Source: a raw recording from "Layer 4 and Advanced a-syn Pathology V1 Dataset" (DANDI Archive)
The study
Alpha-synuclein preformed fibrils, which seed Lewy-like aggregates, were injected into mouse primary visual cortex (V1). Neuronal calcium was then imaged in vivo, in layer 4 at 3-6 months and in other mice at a more advanced stage of pathology.

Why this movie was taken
It is one of many recordings collected to follow V1 activity after injection; nobody chose it for its content, and it may be uneventful. Live Scnn1a-Cre:GCaMP8s mouse 1086, 4 months after injection; the file does not say whether it got fibrils or was a control. Two-photon imaging; GCaMP8s, mainly in layer 4 excitatory neurons, brightens when they fire and does not label aggregates. The run is labelled DG, read as drifting gratings; stimulus times are not stored. Left: fluorescence. Right: dF/F of the same field against each pixel's 30th percentile, black 0% to white +61%; fine speckle is noise, embossed edges are motion. Excerpt of 600 of 1500 raw frames (10 Hz), 4 averaged per frame: 150 frames, 0.4 s apart, 0-59.6 s. Rigidly aligned, smoothed; bleaching uncorrected. Scale not recorded; the view may be rotated or mirrored.

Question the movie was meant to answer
Which labelled neurons change in brightness during the run, when, and are the changes isolated or shared across the field?

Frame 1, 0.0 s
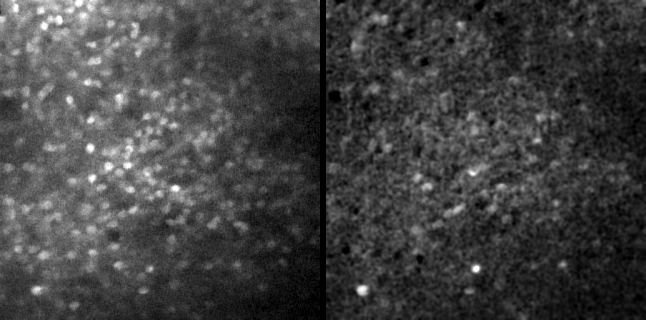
The layer 4 excitatory neurons of mouse visual cortex fill this field as many small, round, GCaMP8s-filled cell bodies. They normally take input from the visual thalamus and from one another and pass it to layer 2/3. When one fires, calcium enters through voltage-gated channels, binds GCaMP8s and brightens the soma; pumps and buffers then clear the calcium, usually within about a second after a brief burst. Drifting gratings, if they were shown, should drive different subsets according to their orientation preference. The experiment asks whether seeded alpha-synuclein alters this activity, but this mouse's treatment is unknown, and aggregates would be invisible here.

At the start, the tissue is not at rest: a signal shared between and within somata averages about 12% above baseline, so the neuropil is probably active, although the indicator is also least bleached now. Individual firing is sparse. Two well-separated somata stand far above this haze in dF/F, so they have probably just fired. A few others in the middle of the field are moderately raised, including a short oblique row that could be neighbouring cells or a process. Many somata that are bright in raw fluorescence show little dF/F, so their brightness probably reflects indicator level or resting calcium rather than a current response. Fluorescence falls off toward one side, where expression, focal depth or optical access may differ, so weak signal there does not prove silence.

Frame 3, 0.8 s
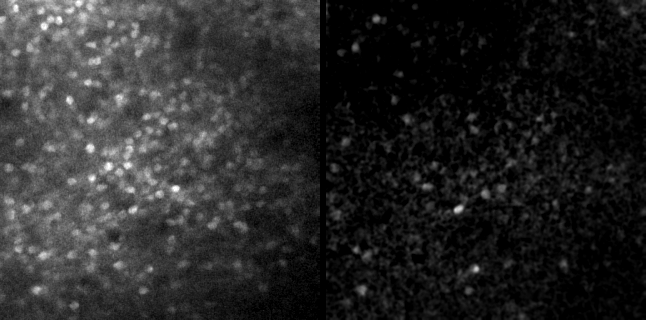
Activity stays sparse while a shared signal across the tissue falls away. One of the two strongly active somata returns most of the way toward baseline, mainly within the first 0.4 s, as expected when calcium is cleared after a brief burst. The other declines more slowly and is still raised, so it probably fired longer or again. In the oblique row, one neuron brightens by 0.4 s and stays bright, now as a compact soma that also stands out in raw fluorescence. This favours a cell body over a process there, and the neuron probably fired as the first was recovering.

Between 0.4 and 0.8 s, dF/F between the somata drops across the field, most where expression is strongest. Synchronous input or firing in the neuropil may have ended, but dark spots and crescent edges vanish too, so the brain settling back into focus could explain part or all of it. The crescent-shaped signal mid-field in the first frame was probably motion, not firing.

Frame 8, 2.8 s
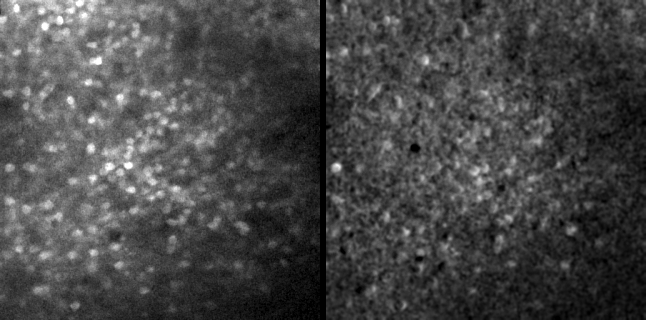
The population quiets first, then a signal shared across nearly the whole field returns. Through 2.0 s, the oblique-row neuron and the slowly recovering one both fade toward baseline, consistent with calcium clearance after firing stops. The background rises modestly at 2.4 s and steeply by 2.8 s, between somata as well as in them.

This rise could be synchronous neuropil activity, driven by a stimulus or by arousal. Crescent edges have also reappeared by 2.8 s, so the tissue has moved a little, and body movement in other mice both shifts the brain and raises V1 activity. Sideways movement mainly makes paired bright and dark edges, however, and would not by itself lift the whole field.

A bright mid-field soma loses nearly a quarter of its raw fluorescence between 0 and 2.0 s, then brightens less than the tissue around it, so by 2.8 s it stands out as a dark spot. Each cell's baseline is taken from the whole clip, so the spot probably marks a neuron firing less than usual rather than an abrupt loss of focus.

Two compact somata are better candidates for individual firing: one near the edge stands out from 2.4 s, and another brightens at 2.8 s in raw fluorescence too.

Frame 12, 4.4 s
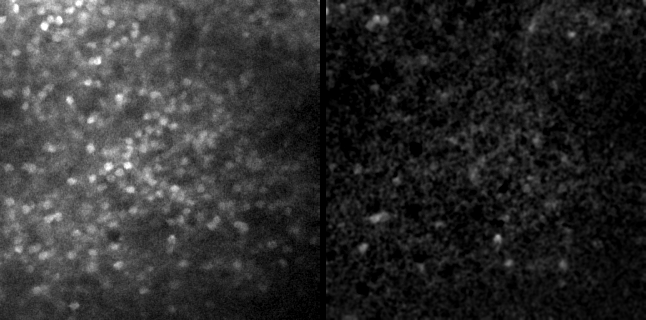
The shared signal drains away, leaving a few layer 4 neurons firing at staggered times. It is still high at 3.2 s, when streaked edges show the tissue moving, and falls in steps to 4.4 s, with much of the fall coming after those edges clear at 3.6 s. This favours synchronous neuropil calcium being cleared over more than a second, although slow refocusing could contribute.

The two candidate neurons from 2.8 s fade within about 0.8 s, as after short bursts. Two other well-separated somata then peak at 3.6 s and are nearly back by 4.4 s. As they recover, a lower soma stays active, and two adjacent cells, or one elongated cell, brighten by 4.4 s. A small cluster in the strongly expressing corner is raised from 3.6 s. These different time courses suggest individual firing.

The dimmed mid-field soma stays below baseline after the motion marks clear, so a brief slip of focus does not explain it; reduced firing is the simpler reading.

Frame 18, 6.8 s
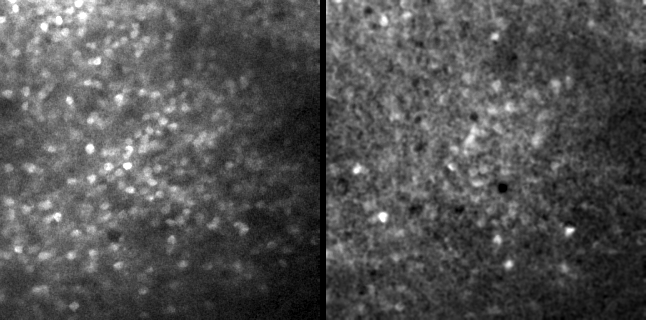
The field first falls to a quiet state like that at 2.0 s, then a shared signal builds again. At 5.2 s the signal between somata nearly disappears, yet a few neurons stay raised, so these are individually active rather than following the background. One near the edge brightens steadily, and another, low in the weakly expressing area, rises from 5.2 s. Two lower somata remain elevated for seconds, longer than clearance after one brief burst would predict, so they probably fire repeatedly. The elongated signal seen at 4.4 s gives way to one compact bright soma, favouring two neighbouring neurons with different timing.

From 6.0 s the background climbs, reaching most of the field by 6.8 s. This peak comes 4 s after the last one, which a recurring stimulus could produce, as could arousal, though crescent edges return mid-field by 6.4 s. A soma below baseline at 4.4 s regains its raw brightness by 6.8 s, whereas another has lost more than a third of its own since the start, in a smooth slide that ends near 6.0 s. Most of its neighbours keep their contrast, so this cell's firing or calcium has probably wound down rather than the focus shifting.

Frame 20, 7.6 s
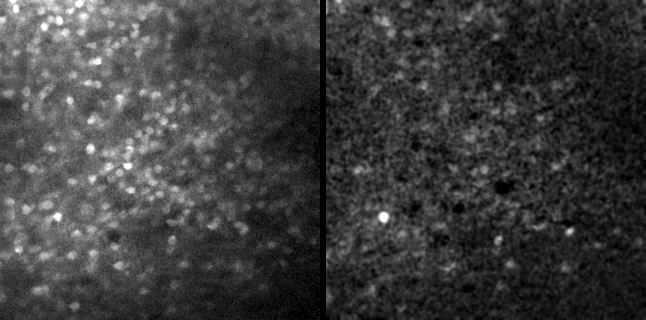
The shared episode subsides partway, leaving individual activity easier to see. The signal between somata falls a little by 7.2 s and to just over half its peak by 7.6 s, as neuropil calcium clearance could produce. Mid-field crescent edges persist at 7.2 s and are largely gone by 7.6 s, so tissue settling cannot be excluded. The last two peaks, at 2.8 and 6.8 s, lie 4 s apart, which hints at a repeating drive but is too little to establish one.

One compact soma stays strongly bright throughout, in raw fluorescence too, so it is probably still firing rather than following the shared signal. A nearby edge neuron falls sharply by 7.2 s, while one in the weakly expressing area and two lower somata stay raised until then and fade unevenly by 7.6 s, as expected when firing stops at different times.

The mid-field soma that had dimmed smoothly up to 6.0 s remains far below baseline after the edges clear. Most somata around it keep their contrast, so reduced firing fits better than a lasting focal shift.

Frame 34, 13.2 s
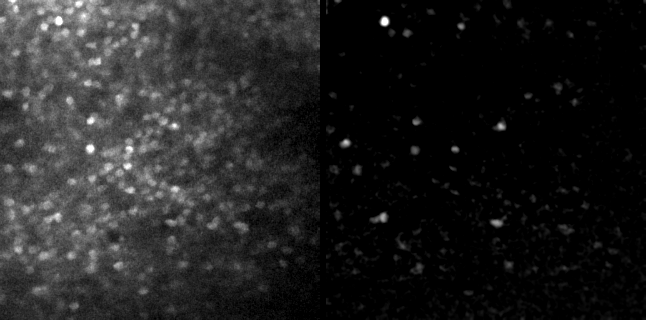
The population passes through further shared episodes, then falls to a quiet state like those at 2.0 and 5.2 s. The signal between somata rises by 8.4 s and subsides by 9.2 s, then climbs by 10.0 s to a stronger peak at 11.2 s, mostly where expression is high. By 12.4 s it is low while streaked edges remain, so motion and shared signal can separate. This favours synchronous neuropil activity. The deepest quiet points so far, near 5.2, 9.2 and 13.2 s, fall 4 s apart, so a regular drive such as a stimulus cycle now looks plausible.

Individual firing cuts across these episodes. Two mid-field neurons brighten during the second, one by 10.4 s and the other by 11.2 s, then weaken by 12.4 s. A neuron in the strongly expressing area stays bright from 10.4 s to 13.2 s, outlasting the background, so it probably fires repeatedly. The compact soma from earlier remains raised until 12.4 s, then weakens. Two others rise only as the field quiets.

The dimmed mid-field soma recovers most of its raw brightness by 11.2 s and then sinks again by 13.2 s, as a neuron that resumes firing and pauses would.

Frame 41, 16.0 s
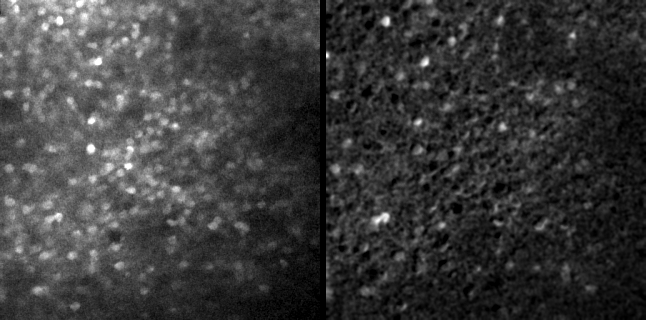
Two more shared rises follow the quiet state, while individual neurons keep their own timing. The signal between somata jumps by 13.6 s, holds at 14.0 s and falls about halfway by 14.4 s, with few streaked edges. This is a clear hint of synchronous neuropil activity. Two bright mid-field somata lose their dF/F together at 13.6 s and both regain it by 15.2 s, so a slip of focus is not excluded. The second rise, from 15.2 s to 16.0 s, brings increasingly embossed edges. These mark a small sideways displacement, which makes paired bright and dark edges but would not by itself raise the field's average.

One upper neuron brightens by 14.4 s and stays raised through 16.0 s, across both low and high background, so it probably fires repeatedly. A lower neuron peaks around 14.0 s and fades by 16.0 s, and an edge neuron fades earlier. The elongated lower pair intensifies only from 15.6 s, now with two lobes, favouring adjacent cells. The neuron active since 10.4 s persists but weakens by 16.0 s.

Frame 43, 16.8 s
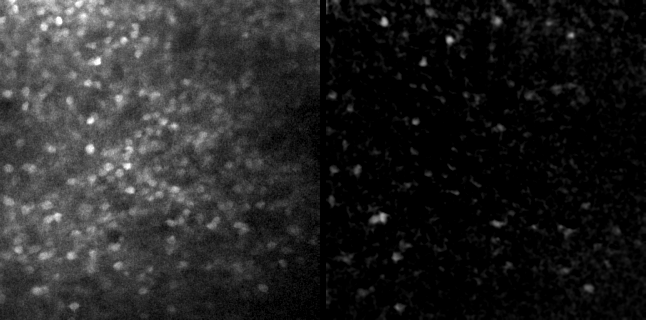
The shared signal collapses, exposing a few layer 4 neurons that are still active. The signal between somata falls steeply by 16.4 s and is almost gone at 16.8 s, with the diffuse haze in raw fluorescence also lower. This speed fits neuropil calcium clearing after synchronous input ends. The embossing looks weaker, but the tissue stays displaced sideways by about the same small amount throughout, and thin arcs persist mid-field at 16.8 s, so sideways motion does not explain the collapse. The quiet point comes 3.6 s after the one at 13.2 s, close to the earlier 4 s spacing.

The lower pair remains the strongest activity but weakens, probably because firing has slowed while some calcium remains. Two mid-field somata and an upper one dim alongside the background, so part of their earlier signal may have been shared neuropil fluorescence. Against this trend, another upper neuron brightens by 16.4 s and is still raised at 16.8 s, and a soma below the pair stands out more by 16.8 s. Their opposite timing favours individual firing over a field-wide cause.

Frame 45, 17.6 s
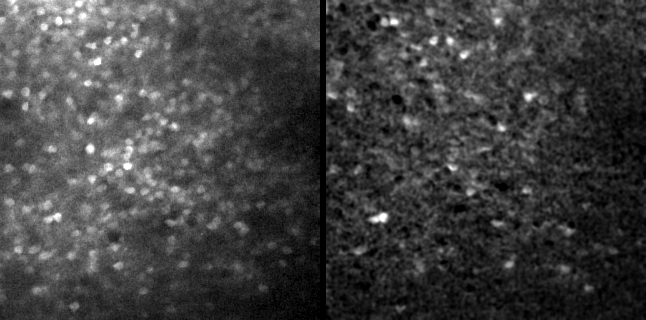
A shared signal builds again within 0.8 s of the quiet state, while a few layer 4 neurons rise well above it. The signal between somata increases modestly by 17.2 s and strongly by 17.6 s, mostly where expression is high, as synchronous neuropil input would produce. The tissue keeps the same small sideways displacement throughout, so a new sideways shift does not explain the rise. Dark soma-sized spots deepen over the same interval, and one upper soma dims in raw fluorescence too; these cells may be less active than usual against a brighter surround, or slightly out of focus.

The lower pair reverses its decline by 17.2 s, before the background peaks, and is strongly bright at 17.6 s, so it has probably fired again. In the upper field, one neuron stays active while two neighbours brighten as compact somata by 17.6 s, also in raw fluorescence. They could share input, but a focal shift could have brought them into view. The soma below the pair fades by 17.2 s against the rising background, consistent with calcium clearing after a brief burst.

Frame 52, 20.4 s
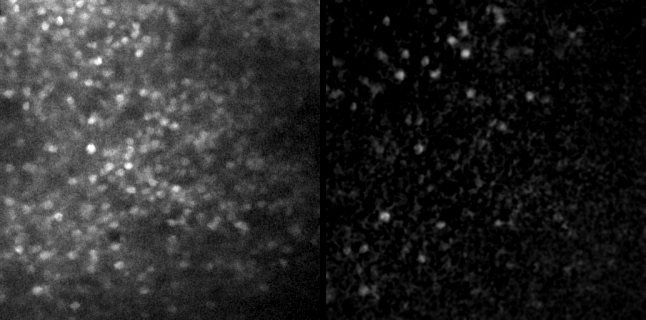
The population moves from sustained shared activity into another quiet state, with a scattered set of layer 4 neurons still raised. The signal between somata stays high to 18.8 s, then drains over about 1.6 s, more slowly than in the previous collapse. At 19.2 s the background is still clearly elevated although most embossed edges have gone, which favours synchronous neuropil activity. Quiet points have now come near 5.2, 9.2, 13.2, 16.8 and 20.4 s, a beat of about 4 s that fits a repeating stimulus.

One lower neuron keeps the same beat. It brightens at 19.6-20.4 s as the shared signal falls, as it did near 3.6, 8.0, 12.0 and 16.0 s, so it probably responds to a fixed moment of the cycle. A second lower neuron brightens from 18.0 s, stays strong at 18.4-19.2 s and fades by 20.0 s, as after a burst. The lower pair weakens by 19.2 s, then one compact soma re-emerges from 19.6 s. Two upper neurons outlast the background, probably through repeated firing. Several neighbours become distinct by 19.6 s and persist; they could share input, although refocusing and the falling background would also make them easier to see.

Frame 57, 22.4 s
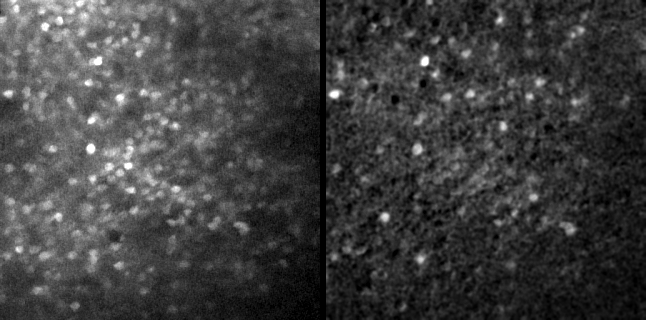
Two shared rises bracket a brief quiet state, and one layer 4 neuron in the upper field becomes strongly active through all of it. Its soma jumps in dF/F by 20.8 s, with raw fluorescence rising too, and stays bright to 22.4 s. It keeps its signal when the background nearly vanishes at 21.6 s, so it probably fires repeatedly, although a dark patch that opens beside it at 20.8 s leaves a lasting focal shift possible.

The first rise, at 20.8 s, is modest and shows little embossing, which suits synchronous neuropil activity. Yet a mid-field soma and a lower one both dim then and recover by 21.2 s, more likely a slip of focus than paired inhibition. The mid-field soma then strengthens to 22.0 s. The second rise, from 22.0 s, brings embossed texture and sharp dark somata, so motion probably contributes more. An edge neuron brightens sharply with it, far above the background, so it has probably fired. Several upper neighbours raised at 20.4 s fade at different times.

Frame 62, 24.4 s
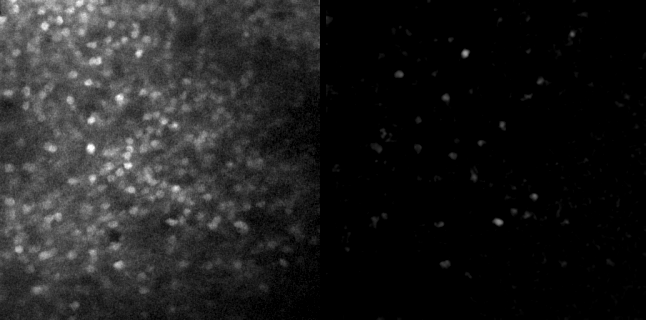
The shared episode peaks and then drains into the quietest state so far, leaving a handful of layer 4 neurons above baseline. The signal between somata is highest at 22.8 s, falls through 23.6 s and is essentially gone at 24.4 s, when the raw haze is lower too. Neuropil calcium clearing over more than a second would fit, and the quiet point again arrives about 4 s after the last. Some motion accompanies the fall: a mid-field cluster flares at 22.8 s, then a dark soma opens beside it at 23.2 s amid streaked texture.

The upper neuron active since 20.8 s weakens from 23.2 s and is gone by 24.4 s, and the edge neuron fades by 23.6 s, so their firing has probably stopped. A different upper neuron and a lower soma brighten sharply at 22.8 s and outlast the background to 24.4 s, which suggests repeated firing. The lower neuron that keeps the 4 s beat brightens once more at 23.6-24.4 s, as the background falls. Another upper soma emerges only from 23.6 s. The two dark upper somata persist past the peak, but with the whole field near zero dF/F at 24.4 s, their recovery cannot be judged there.

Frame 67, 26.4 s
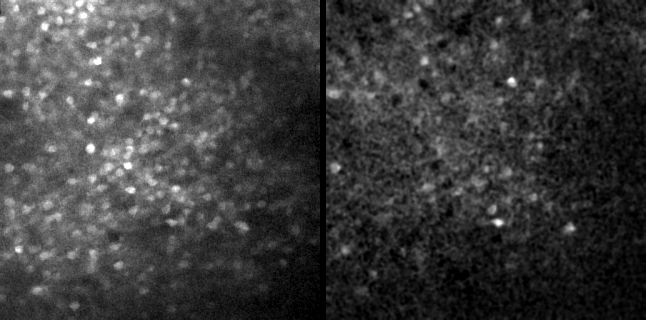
The population falls to a still quieter state, and then a shared signal returns abruptly. At 24.8 and 25.2 s nearly all of the tissue sits at or below baseline, leaving mainly one upper neuron and one lower neuron clearly raised. Faint scattered activity reappears at 25.6 s, then the signal between somata jumps by 26.0 s and strengthens by 26.4 s, mostly where expression is high. The rise shows few crescent edges, which favours synchronous neuropil input. Several dark upper and mid-field somata appear with it at 26.0 s, however, and partly fill in by 26.4 s, so a shift in focus may contribute.

The lower neuron persists through the silence and brightens again during the rise, probably by firing repeatedly. The upper one fades and does not follow the background back up, as expected when its firing stops. By 26.4 s another upper soma stands out sharply, in raw fluorescence too, and an edge neuron and one in the weakly expressing area rise from 26.0 s. These have probably fired, perhaps driven by the same input.

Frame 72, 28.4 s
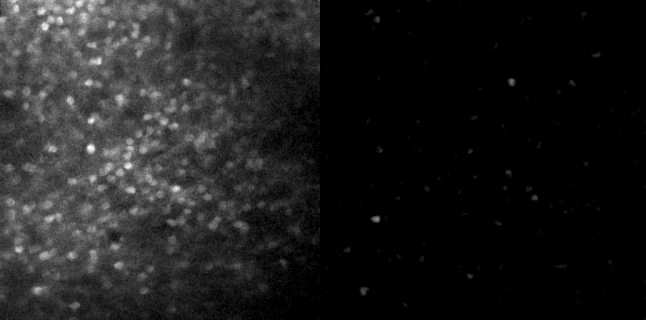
The shared episode peaks and then drains, while individual layer 4 neurons start and stop on their own schedules. The signal between somata is strongest at 26.8 s and declines stepwise to 28.0 s, as neuropil calcium clearing over about a second would. By 28.4 s nearly the whole field is below baseline, after a further drop of 12-16% everywhere in 0.4 s, even in the weakly expressing area. The cells keep their usual places and sharpness through this drop, so loss of focus is unlikely. The trough also arrives on the 4 s beat, about 4 s after the previous one, which suggests that a shared, repeating drive has paused. Below baseline here means below each cell's own low level for the clip, so it does not prove silence.

The sharp upper neuron peaks around 26.8 s and fades slowly but is still visible at 28.4 s, probably because firing tapers. The lower neuron and the one in the weakly expressing area lose most of their signal by 27.6 s. Two other lower somata go against the decline: one strengthens by 28.0 s and stays raised, and another brightens abruptly at 28.4 s, in raw fluorescence too, so it has probably just fired. The dark upper somata recover by 27.6 s, but one mid-field soma stays dark through 28.0 s, from a focal shift or reduced firing.

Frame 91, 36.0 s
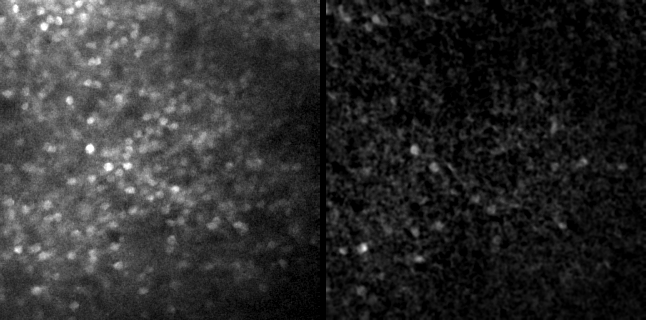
The population leaves its near-empty state, passes through a modest shared episode, falls silent-looking again at 32.4-33.6 s, then enters a second rise at least as strong. The background returns across the whole field at 29.2 s, slips back at 29.6 s, more in the upper field than the lower, and is raised everywhere from 30.0 to 31.6 s. It drops within 0.4 s at 32.4 s, close to 4 s after the previous trough. From 34.0 s it is back, and it lingers unevenly to 36.0 s.

Individual firing is staggered. The lower neuron raised at 28.4 s strengthens and lasts to 32.0 s, while the one that had just brightened fades by 29.6 s. A neuron in the weakly expressing area flares at 30.0-30.8 s and fades by 32.0 s, as after a burst. An upper neuron active from 30.8 s stays visible in the quiet at 33.6 s and fades only by 36.0 s. The lower neuron on the 4 s beat brightens at 32.0 s and again at 36.0 s. The steadily bright mid-field soma rises sharply by 34.0 s and is strongest at 34.8-35.2 s. By 36.0 s it has weakened while a neighbour brightens in raw fluorescence too. These offset timings favour separate firing over one shared drive.

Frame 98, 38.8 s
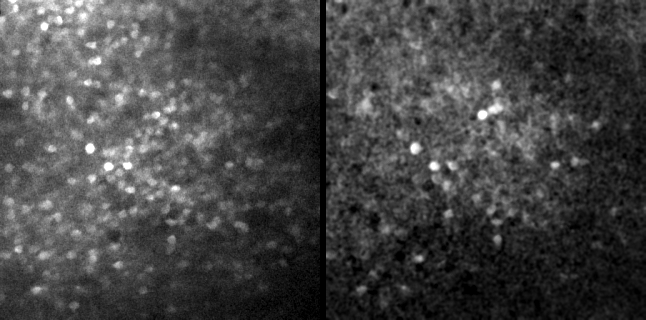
The population quiets to a near-empty state at 37.2-37.6 s, and then a shared signal returns as several layer 4 neurons activate one after another. The neighbour of the steadily bright mid-field soma strengthens from 36.4 s and stays intensely bright through the trough, against the field-wide drop, so it is probably firing repeatedly. The steady soma declines from 36.8 s to 37.6 s and rebrightens from 38.0 s, again on separate timing.

The signal between somata rises from 38.0 s and is strong by 38.8 s. It gains nearly 30% over the trough in the upper and middle field, but only about half as much in the lowest part. Few embossed edges accompany it, which favours neuropil input that is stronger in one region, although a tilt in focus could also make it uneven. A second neighbour and an upper soma appear from 38.0 s. An upper mid-field neuron then jumps within 0.4 s at 38.8 s, in raw fluorescence too, beside one or two brightening cells. These have probably just fired, perhaps sharing the same input.

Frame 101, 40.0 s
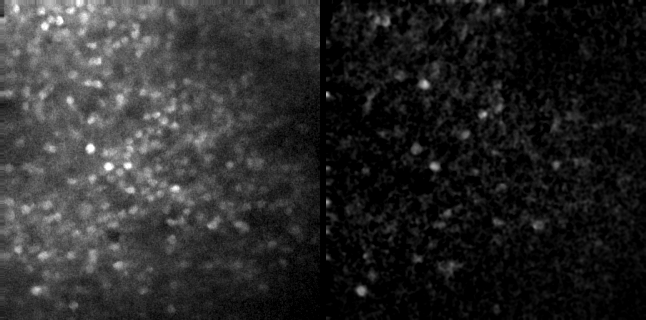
The shared signal falls in two steps over 1.2 s, leaving a few layer 4 neurons that fade or start on separate schedules. The signal between somata drops steeply by 39.2 s with few embossed edges, holds at 39.6 s, when streaked edges appear, and drops again by 40.0 s. The decline began before the obvious motion, which favours neuropil calcium clearing. At 40.0 s the field is dim but not empty, still above its deepest troughs.

The steady mid-field soma and its intensely active neighbour both weaken from 38.8 s, the steady one faster, halving by 39.6 s; the neighbour is still clearly raised at 40.0 s, probably as repeated firing tapers. The upper mid-field neuron that jumped at 38.8 s stays bright to 39.2 s, then fades together with the adjacent signal, as after a short shared burst.

Against the falling background, a lower neuron near the edge strengthens by 39.6 s and an upper soma stands out by 40.0 s. Both have probably fired, although motion makes the upper one's onset less certain. The lower neuron that follows the 4 s beat brightens weakly at 40.0 s.

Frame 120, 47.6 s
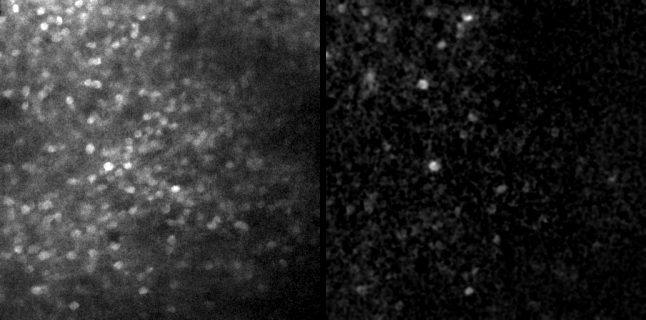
The layer 4 population passes through another shared rise, a trough, a brief second rise and a shallower trough. The signal between somata peaks at 42.8 s, as synchronous neuropil input could produce, is patchy and streaked by 44.0 s, and is nearly gone from 44.4 to 45.2 s, on the 4 s beat. It recovers at 45.6-46.0 s, drops again at 46.4 s and starts back by 47.6 s. The first trough is uniform across the field, so shared drive has probably paused, though motion is larger than usual here.

The strongest single event is in the weakly expressing area: one neuron brightens from 41.2 s, nearly doubles its raw signal by 42.0 s and fades by 44.4 s, so it has probably fired a long burst. The upper soma whose onset was uncertain peaks near 40.8 s and remains compact at 42.4 s, now better evidence of firing; it is lost by 44.4 s and back at 47.6 s. Two adjacent lower mid-field cells brighten together by 41.2 s, perhaps sharing input, and fade by 44.0 s. The beat-following lower neuron brightens at 44.0 s, as the background falls.

Of the two bright mid-field neighbours, one regains strong dF/F by 47.6 s, whereas the other stays dim in raw fluorescence too, from reduced firing or lost focus.

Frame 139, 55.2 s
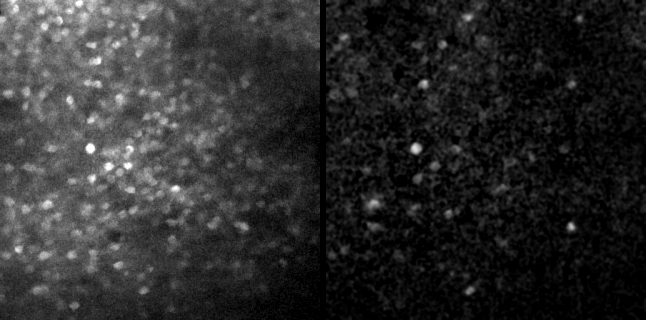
The layer 4 population shows another shared rise between two troughs, while a mid-field trio becomes strongly active. Background signal is low at 48.4-48.8 s, returns across the field at 49.2 s and peaks at 50.4 s, somewhat stronger in the upper field than the lower.

From 52.4 to 53.2 s almost the whole field is below baseline and raw fluorescence is lower, most in the upper field. Individual firing shows that this is not loss of focus: the lower neuron that follows the 4 s beat gives its brightest response at 51.6-52.4 s, more than 50% above its baseline at its peak, just as the shared signal falls away. Several upper somata also stand out at 52.4 s. The beat therefore seems to hold different neurons at different moments, as a stimulus cycle would. The trough still does not prove that other cells are silent.

Of the trio, one neuron strengthens far more at 50.4 s. Its dF/F nearly vanishes at 52.8-53.2 s with the field, and it is intense again from 53.6 to 55.2 s, suggesting shared input with unequal, repeated firing. An upper neuron bright from 49.2 s is lost by 52.8 s and only partly back at 55.2 s, whereas one in the weakly expressing area emerges faintly at 54.0 s and strengthens, so it has probably just fired.

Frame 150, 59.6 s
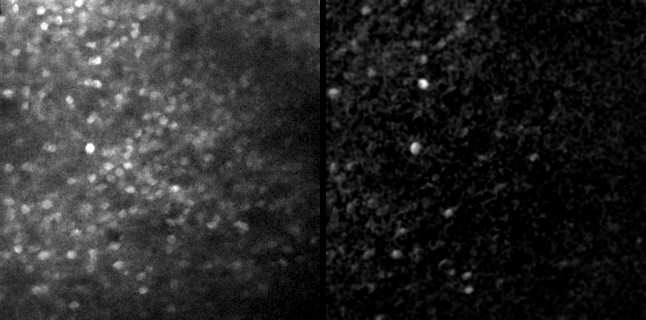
The layer 4 population drops into another near-empty trough and begins an uneven recovery, with a few neurons firing in turn. At 56.8 s almost the whole field is below baseline, even over the brightest mid-field soma, which has partly returned by 57.6 s and is strong again at 59.6 s. This trough follows the last by about 4 s, and the cells keep their usual sharpness in it, so a pause in shared drive fits better than a slip of focus. A field-wide brightness change would be hard to tell apart in any single trough, and none of this proves silence.

Individual timing survives. The beat-following lower neuron brightens at 56.0 s as the field falls. Another lower neuron, lost at 56.0 s, flares at 57.6 s while the field is still quiet, then declines by 58.8 s, so it has probably fired a brief burst. An upper soma peaks at 58.8 s and is nearly back by 59.6 s, just as a neighbour that was faint at 58.8 s becomes intensely bright. Opposite changes in such close cells favour separate firing. The neuron in the weakly expressing area fades by 56.0 s, as after a short burst.

Across the run, a shared rise and fall repeating about every 4 s, probably the stimulus cycle, overlies sparse, independently timed activity. Without stimulus times its cause stays an inference.

